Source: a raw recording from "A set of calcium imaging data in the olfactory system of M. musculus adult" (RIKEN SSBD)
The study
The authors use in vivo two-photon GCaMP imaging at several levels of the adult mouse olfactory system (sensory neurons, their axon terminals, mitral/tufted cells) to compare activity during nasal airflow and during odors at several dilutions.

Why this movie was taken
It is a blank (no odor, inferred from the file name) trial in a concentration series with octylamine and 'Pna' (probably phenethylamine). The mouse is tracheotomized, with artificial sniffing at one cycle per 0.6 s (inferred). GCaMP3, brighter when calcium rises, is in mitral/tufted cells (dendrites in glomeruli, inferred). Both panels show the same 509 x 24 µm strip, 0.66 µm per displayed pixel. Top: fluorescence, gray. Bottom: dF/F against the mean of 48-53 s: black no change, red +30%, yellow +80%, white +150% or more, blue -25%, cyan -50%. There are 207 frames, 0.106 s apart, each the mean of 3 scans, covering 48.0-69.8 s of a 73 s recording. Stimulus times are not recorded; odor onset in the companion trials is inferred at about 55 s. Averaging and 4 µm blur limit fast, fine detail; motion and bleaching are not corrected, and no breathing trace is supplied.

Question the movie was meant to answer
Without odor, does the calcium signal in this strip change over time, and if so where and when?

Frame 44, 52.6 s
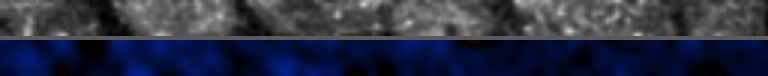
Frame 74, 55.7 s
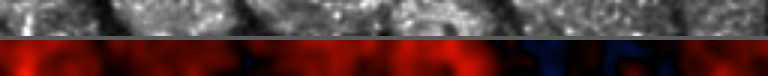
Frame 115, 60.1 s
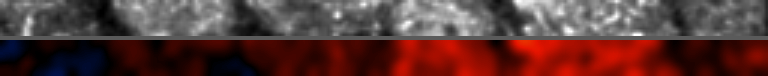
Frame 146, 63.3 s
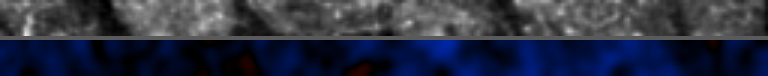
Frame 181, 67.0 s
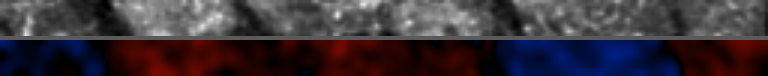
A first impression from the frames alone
One glomerulus gives on and off bursts around the episode and is suppressed between them. Seen: the end glomerulus has a large single crest at 55.7 s (about 17%), sits below its mean at 57.3-59.7 s while the fourth and fifth are high, and bursts again at 61.8-61.9 s (about 11%). The bursts are about 6 s apart. Inference: it may sense transitions, as a pressure or flow step would produce, or the second burst could be rebound after release from inhibition. A glomerulus that reports edges while neighbors report the sustained phase would split stimulus timing from stimulus identity.

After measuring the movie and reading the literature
One smell-relay unit flares when the stimulus ends
In one mouse, one relay unit of the smell center brightened for about one sniff near the apparent end of the stimulus in all five trials opened (one no-odor, four odor), while the flare at the beginning appeared only in the no-odor trial; why it flares is untested.

The observation holds in the blank, but the two-edge interpretation fails its test: the on burst appears in 0 of 4 odor trials. What survives is the off burst, in 5 of 5 trials, one glomerulus, one mouse.

In the blank, the left-end glomerulus (G1) follows the 0.6 s sniff weakly, gives one large crest at 55.7 s (16.6%), is mildly suppressed while the fourth and fifth glomeruli are active, and crests again at 61.8-61.9 s (11.3%). These sniffs hold its five brightest frames. Shifts are tiny and G5 is flat at the first crest, so neither motion nor a brightness step explains it. The second event is a sharp rise from a lowered level; its sniff average is ordinary.

The blank suggested a ten-sniff spacing. I took onset in each odor trial from the jump in other glomeruli and asked what G1 does ten sniffs later. It rises abruptly in 4 of 4, by 12.9-22.6 points, where 55 baseline rises never exceed 6.3. Permuting sniffs in the odor trials alone gives p=6e-5, and no other glomerulus in the strip shows this consistently. Three separate parts of G1 show it. In the octylamine 1:900 trial, about a second late, the burst shifts too; at the shared clock time nothing happens. That is the only trial separating stimulus time from clock time.

Several results narrow this. In odor trials G1 falls in the onset sniff and then climbs, so suppression between edges is a blank-only feature. In the blank G4 joins the on burst. In octylamine 1:300 three other glomeruli join the off rise, and in Pna 1:300 G2 does. In color the 1:300 Pna rise is only G1's second largest. If the blank's onset is read from G5, one sniff later, the blank's burst falls at sniff nine. The rises look similar in the compressed color scale but vary twofold in gray.

Cause is untested. Release from inhibition fits the blank, yet G1 bursts from an excited state with odor. A valve flow step is possible, but G2, the strongest follower of the sniff, is unchanged at both blank edges. Half-strength stimulus in edge sniffs fits the blank, where G4's first and last responses are half-size, but fits octylamine poorly. The blank probably carried trace odor or a flow step, since G4 and G5 rose by over 30%. Stimulus end itself is inferred, as no valve trace exists.

OFF responses are known in mouse mitral/tufted glomeruli (PMC13066794) and juxtaglomerular cells (PMC3578271). What is left as new is narrow: a one-sniff burst near stimulus end, added to an excited glomerulus in four odor trials and seen in one blank. The probable source paper could not be read.

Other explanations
1. Flow or pressure step at valve switching (about 20%). For: present with and without odor; both edges in the blank. Against: G2, which follows the sniff most strongly, is unchanged at both blank edges (+0.3, +1.6); G1 falls at onset in 4 of 4 odor trials. The rise is not a fixed size: 13-23 in color but 29-60 in linear gray, so constancy does not support it.

2. Weak or mixed stimulus in the edge sniffs, with G1 excited at low dose and inhibited at high dose (about 25%). For: in the blank G4's edge sniffs are about half-size (21 and 17 against 30-38) and G5 is silent in the first; non-monotonic mitral/tufted glomeruli are common (PMC11908152). Against: G1 is larger with Pna300 than Pna2700 (72% against 47% at sniff 10); G5 barely changes in the octylamine off sniffs.

3. Motion, focus, brightness or splice (under 2%): checks.

4. Spontaneous bursts (off, under 3%; on, about 10%, since seen once, though G4 responds in the same sniff).

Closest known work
NEAREST: PMC13066794 (opened): two-photon imaging of mouse mitral/tufted glomeruli; ON and OFF responses anticorrelated, OFF activity persistent. Same: glomerular OFF responses in the same cell class. Left as new: a burst of about one sniff, added to an already excited glomerulus in 4 odor trials and also present in 1 blank. No blank result appeared in the passages read.

PMC3578271 (opened): juxtaglomerular cells with transient OFF responses that move with stimulus duration; different cells, odor stimuli.

PMC11908152 (opened): mitral/tufted glomeruli that increase then decrease with concentration; supports the edge-dose rival.

PMC8059884 (opened): suppression of mitral/tufted calcium mostly mirrored in glutamate input, which weakens accounts by lateral inhibition.

PMC12506969 (opened): airflow sensing in mouse bulb; cites Iwata 2017 for airflow rate changing amplitude, not phase. No glomerular offset burst in passages read.

PMC8691435 (abstract only): honey bee, clean-air pulses evoke glomerular patterns coding stimulus dynamics.

PMC6596515: airflow patterns in the bulb; not in the open collection, not read.

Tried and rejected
Motion/focus; global brightness, since G5 is flat at frame 74. Averaging of 3 scans and 4 um blur limit timing to about 0.1 s and could round a burst, but cannot create a multi-frame rise in one glomerulus; the gray panel, without that blur, and three sub-zones show it. The 48-53 s baseline fixes the zero, not sniff-to-sniff rises. The strip excerpt (six glomeruli) may hide others. Color decoding compresses size; my earlier reading of a nearly constant increment failed in gray. On-edge detector: 0 of 4. Off-crest delay relative to G2: G1 already lags 0.02-0.09 s at baseline, so no evidence.

